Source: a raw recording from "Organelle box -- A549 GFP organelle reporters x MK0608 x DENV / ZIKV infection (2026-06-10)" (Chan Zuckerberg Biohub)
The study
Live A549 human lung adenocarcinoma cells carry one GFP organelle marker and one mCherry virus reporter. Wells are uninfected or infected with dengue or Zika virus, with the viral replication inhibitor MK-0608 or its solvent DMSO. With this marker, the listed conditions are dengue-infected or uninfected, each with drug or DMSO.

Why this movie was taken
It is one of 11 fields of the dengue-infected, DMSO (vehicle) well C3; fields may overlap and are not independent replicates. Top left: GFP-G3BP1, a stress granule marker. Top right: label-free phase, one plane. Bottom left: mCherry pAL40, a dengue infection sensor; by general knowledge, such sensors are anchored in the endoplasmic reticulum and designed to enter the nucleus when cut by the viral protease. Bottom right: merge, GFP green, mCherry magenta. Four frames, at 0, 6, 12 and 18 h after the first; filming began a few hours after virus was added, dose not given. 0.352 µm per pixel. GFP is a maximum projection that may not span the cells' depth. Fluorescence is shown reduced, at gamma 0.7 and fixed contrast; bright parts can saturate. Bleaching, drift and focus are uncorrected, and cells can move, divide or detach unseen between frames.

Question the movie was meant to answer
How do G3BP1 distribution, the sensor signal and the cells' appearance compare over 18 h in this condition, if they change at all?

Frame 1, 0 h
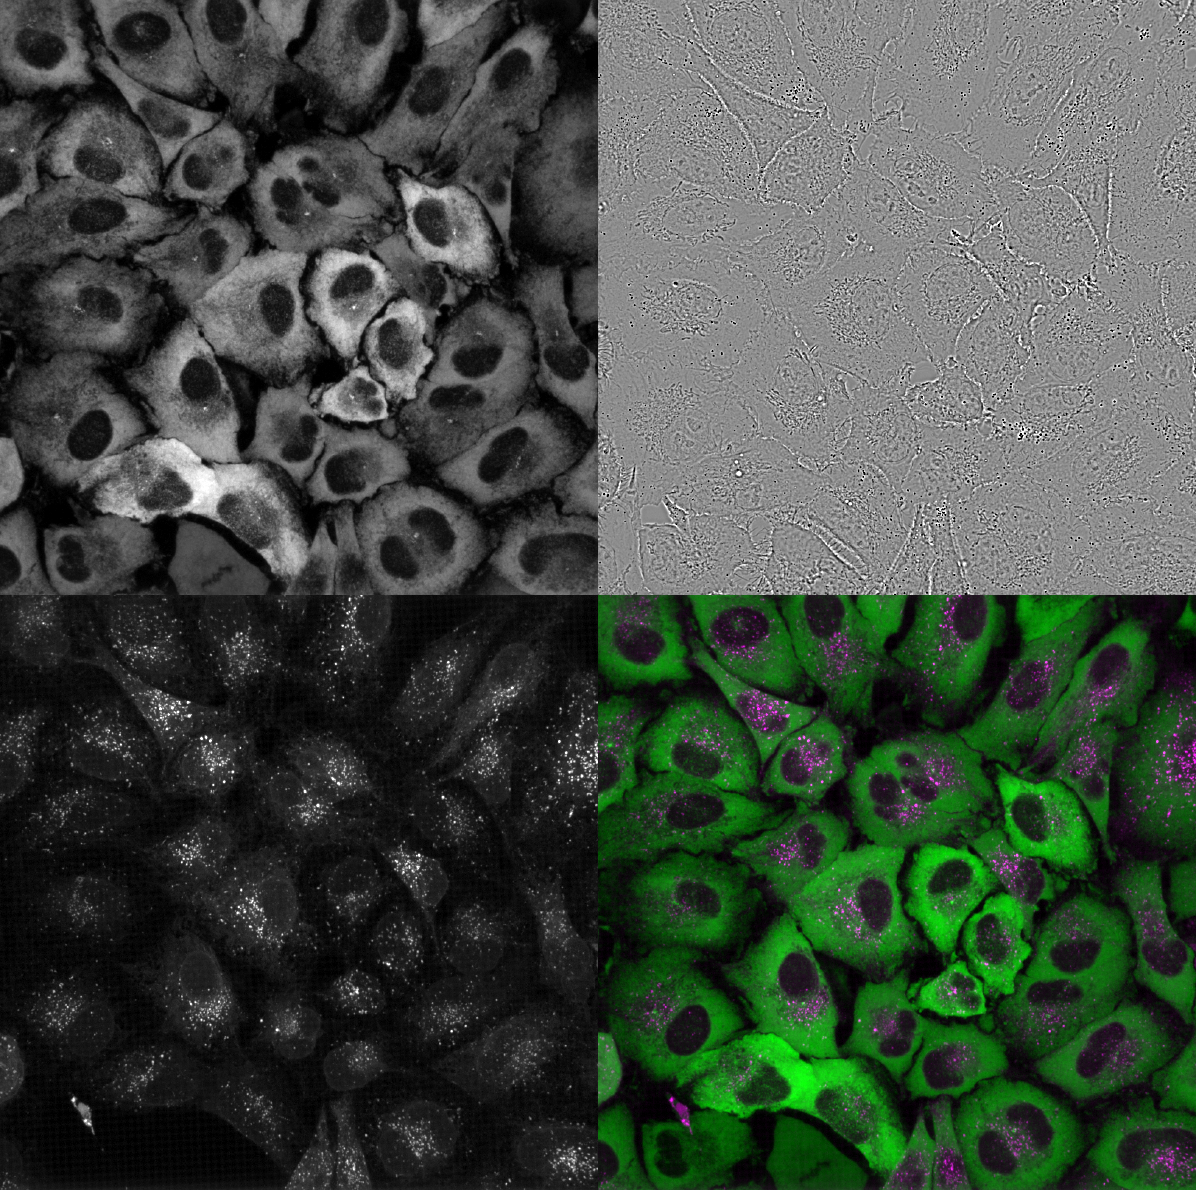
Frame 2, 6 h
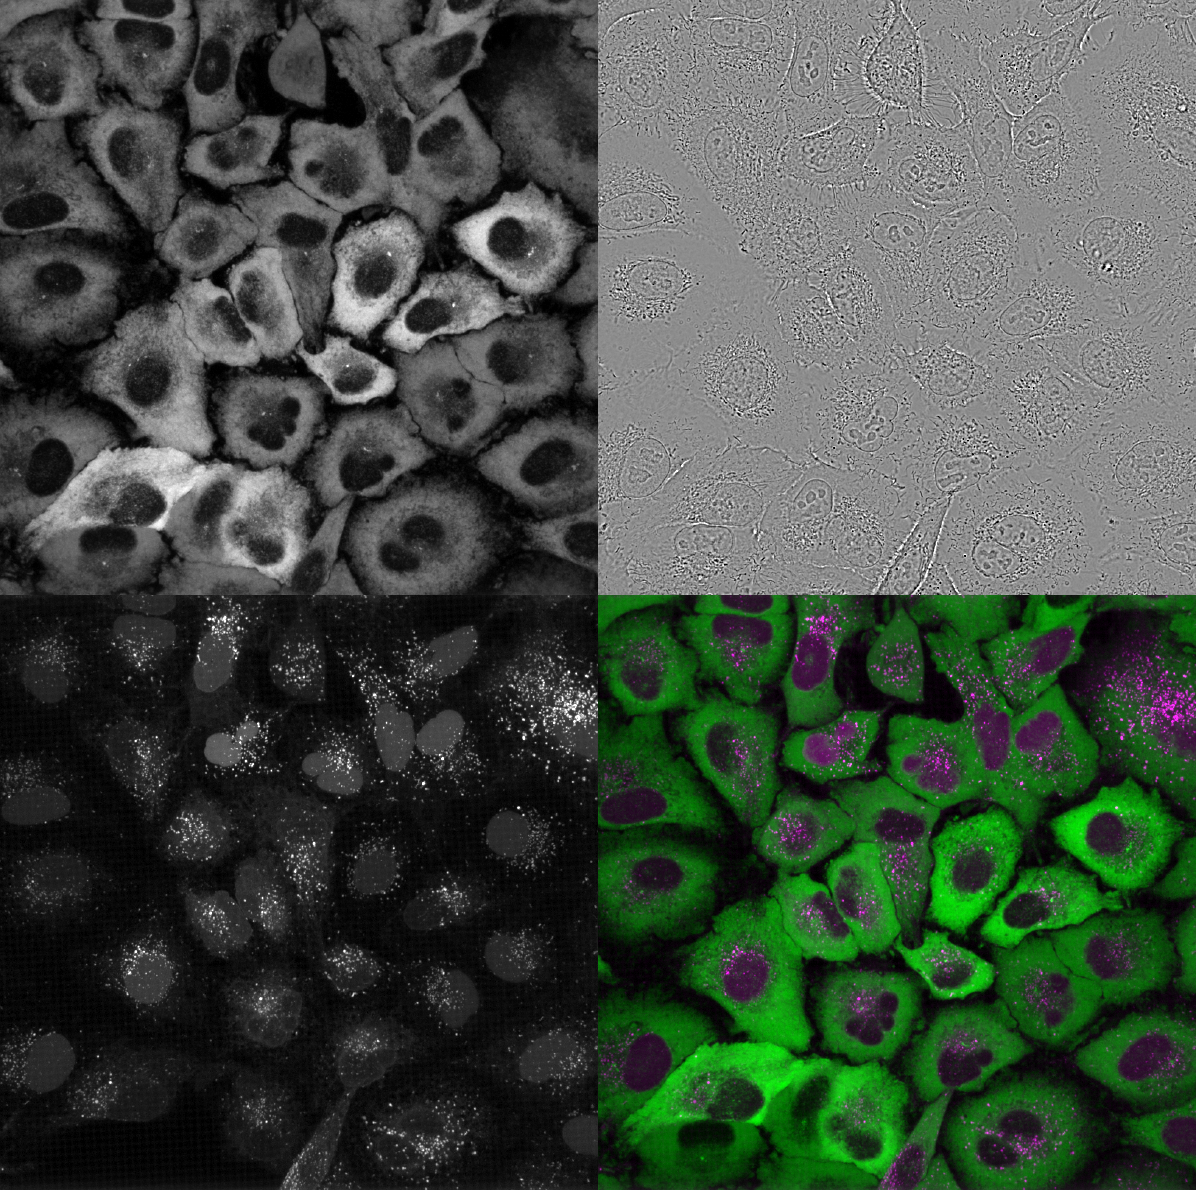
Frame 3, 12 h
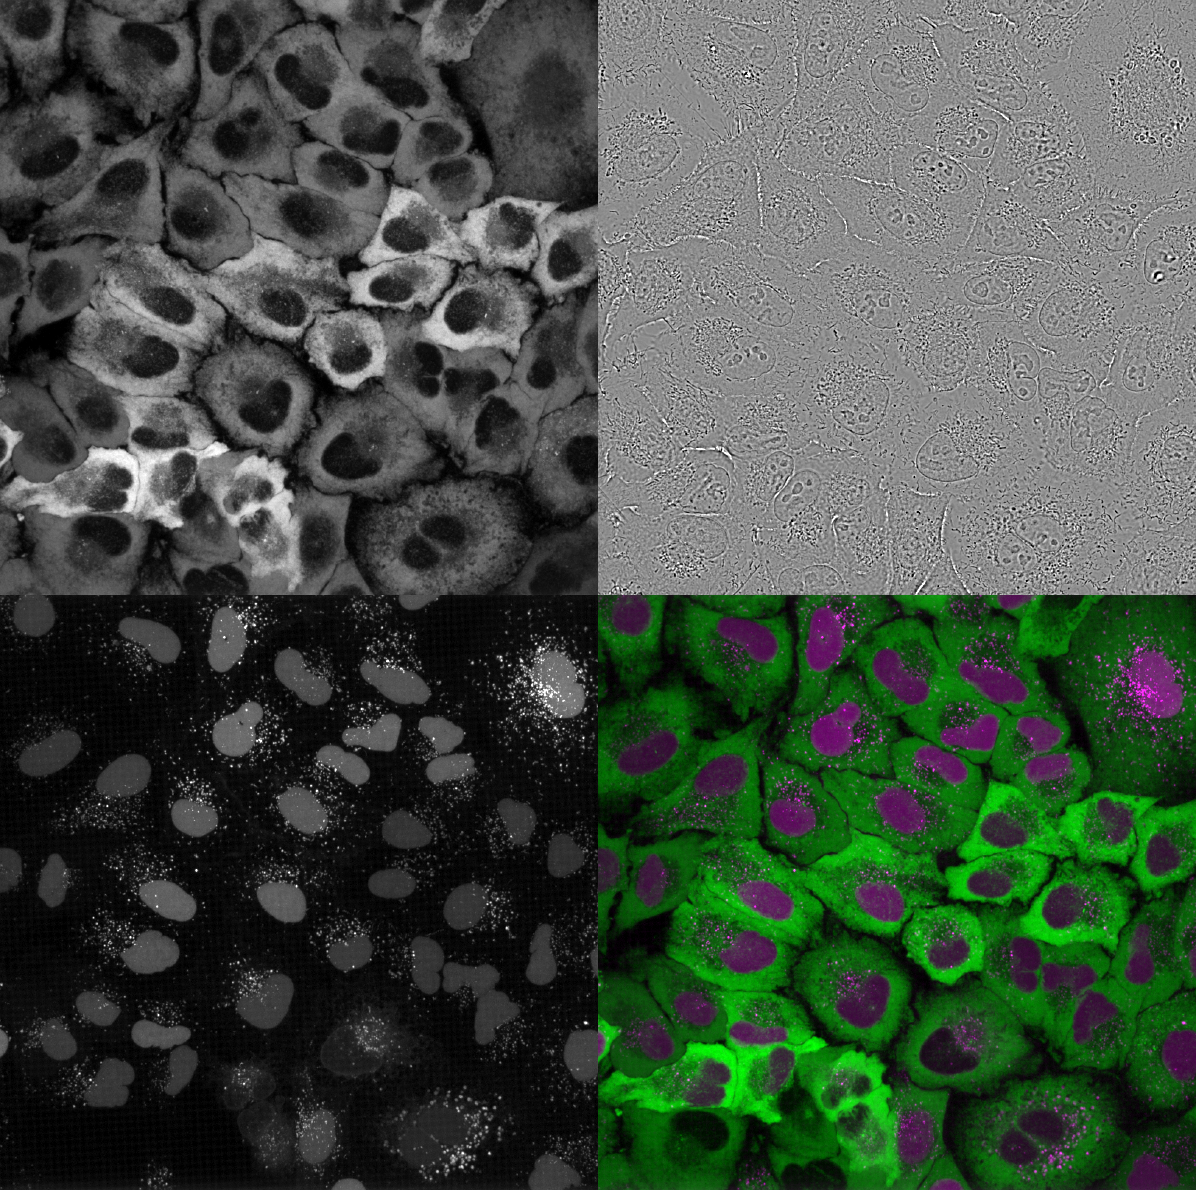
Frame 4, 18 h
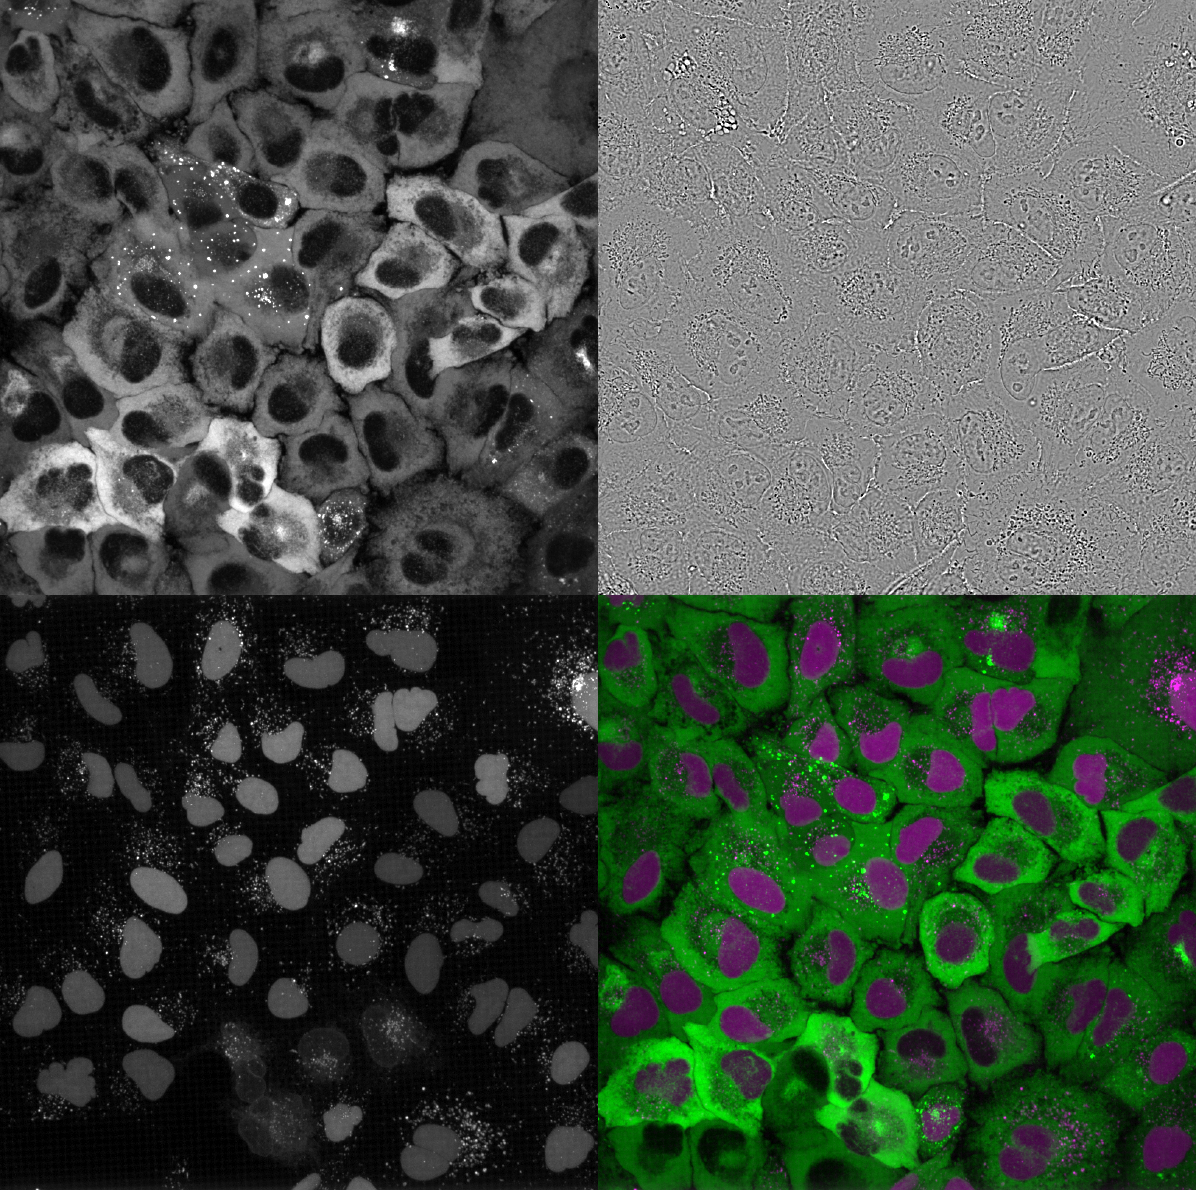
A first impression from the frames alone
Several nuclei appear to share one even cytoplasm containing G3BP1 foci, where cells had distinct borders and unequal G3BP1 six hours earlier. Seen: at 18 h several sensor-filled nuclei lie in smooth cytoplasm of intermediate G3BP1 level with poorly visible borders; at 12 h cells near this position had clear borders and differed more than twofold in G3BP1. Inference: the cells may have fused and mixed contents, which would also let a stress state spread between nuclei and explain why the foci are contiguous. Dengue fusion protein normally acts at low pH in endosomes and large syncytia are not a typical outcome in mammalian epithelial cells, so overlap or rearrangement is the safer default. Six-hour gaps prevent tracking each cell.

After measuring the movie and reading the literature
Cell borders fade, but shared cytoplasm is not shown
In one patch of infected cells with stress granules the borders fade by 18 hours, but the patch still has a dim part and a brighter part where dim and bright cells stood before, so merging of the cells is not shown.

The fused look is real as an appearance in one patch; shared cytoplasm is not shown. The tests that would decide it, a membrane marker, photobleaching across borders or frequent frames, are not available, so membrane continuity is untested throughout.

At 18 h four sensor-filled nuclei lie in smooth, granule-bearing cytoplasm with few dark borders. It is not one even pool. Cytoplasm around N1 and N2 has a median of 191 approximate linear units; around N3 it is 333 and around N4 289. Those ratios stay at 1.47-1.80 when the corners of the hand-drawn regions are moved. At 12 h a dim cell, A (244), and two bright ones, B (345) and C (325), stood at these places. Open mixing between dim and bright cells should have lowered the contrast; it did not fall. Identities across six hours rest on position and level.

One nucleus of A (1898 px) may have divided into N1 and N2 (1307 and 1004 px), whose sensor signals are close (206 and 213). This is inferred.

How uneven can one cytoplasm be? In three usable granule-bearing cells the most unequal split is 1.05-1.13, and 1.29 in a fourth with a partly unmasked nucleus, against 1.75 and 1.51 when N1+N2 is joined with N3 or N4. Two more comparison cells gave 3.20 and 1.71; their nuclei turned out to be unmasked. But B and C at 12 h, apparently single, split by 1.86 and 1.62, so uneven G3BP1 alone does not prove a border. Along one profile N2 meets N3 as a level and then a step, with a phase line there, yet only 7 of 15 rays from N2 rise 1.5-fold, and the lower edge is gradual. Local contrast did not discriminate.

N3 and N4 show no seam. They cannot test mixing, since B and C were already similar. Missing border dips are common: 32-55% of scored neighbouring pairs exceed 0.8, including N2-N3 despite its step. A maximum projection of sloping or overlapping edges can produce the fused look.

Faint borders between granule-bearing neighbours occur in two other fields of the same well. One drug-treated and one uninfected field showed no such granule-filled cells by eye, which bears on granules, not fusion.

The dataset has no paper. The nearest paper opened reports isolate-dependent dengue syncytia in U251 and mosquito cells. Nothing new is established here: separate cells with hidden borders remain the best reading, at about 75%.

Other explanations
1. N3 and N4 share cytoplasm (fusion or incomplete division): about 12%. For: no dip. Against or neutral: B and C had similar levels at 12 h, so mixing cannot be tested; sensor means were 201/215 at 12 h and 230/265 at 18 h, so they did not converge, though focus and nuclear volume affect these.
2. Partial or very recent fusion of dim with bright cells: about 8%. For: gradual lower edge, 8 of 15 rays without a strong rise. Against: the level-then-step profile at N2's right side and the phase line there. An oblique overlap also gives a gradual edge.
3. Complete mixing of all four: about 1%. Against: medians 191, 333, 289.
4. Other cells moved in, so the 12 h to 18 h matches are wrong: about 4%. This removes the before/after comparison but not the two levels at 18 h.
5. Projection: a maximum projection can erase a sloping border and produce the fused look; this is part of the main explanation. Gamma was inverted; fixed contrast and saturation affect granules more than the cytoplasm measured.

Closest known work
Nearest opened: PMC10476378 (matched passages). DENV3 MG-20 forms syncytia in human U251 glioblastoma and C6/36 mosquito cells; PV_BR causes no visible effect in U251. Same: dengue and apparent multinucleation in human cells. Differs: glioblastoma, days after infection, isolate dependent; passages read do not show A549. What is left as new here: nothing established, since fusion is not shown.
PMC7767094 (opened, matched passage): review of viral cell fusion; the passage returned only names dengue glycoprotein as a class II fusion protein.
PMC5225315 (opened, matched passages): no detectable stress granules in dengue-infected Huh7 cells there, with few sporadically oscillating ones cited from earlier work; concerns granules, not fusion.
PMC9640912 (not opened; abstract opening): dengue protease-dependent dual reporter.

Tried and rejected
- Border-dip ratio: finds visible gaps (A-C 0.08, tail-rn 0.07) but scores N2-N3 as 1.0, and 32-55% of scored neighbour pairs in the four infected fields exceed 0.8. Not a fusion test. N3-N4 lay beyond its 110-px limit.
- First ray test from a point near N2's nucleus: rejected, rays crossed the nuclear edge. Repeated with nuclei excluded: 7 of 15 rays at 1.5 or more; the widened nuclear mask also covers the right-hand step, so that ray is uninformative.
- Local contrast over 12 px: does not discriminate.
- Most-unequal-split comparison: two of six comparison cells fail through unmasked nuclei, one partly.
- Summed G3BP1: total 4.75M to 4.70M; conserved under fusion too. Per presumed cell 1.02M to 0.92M, 2.03M to 1.84M, 1.69M to 1.94M, rough.
- C3_6 pair: a faint seam visible by eye at 12 h gives no dip, so profiles miss thin borders.
- Texture: smoother at most 18 h spots, ranges overlap.

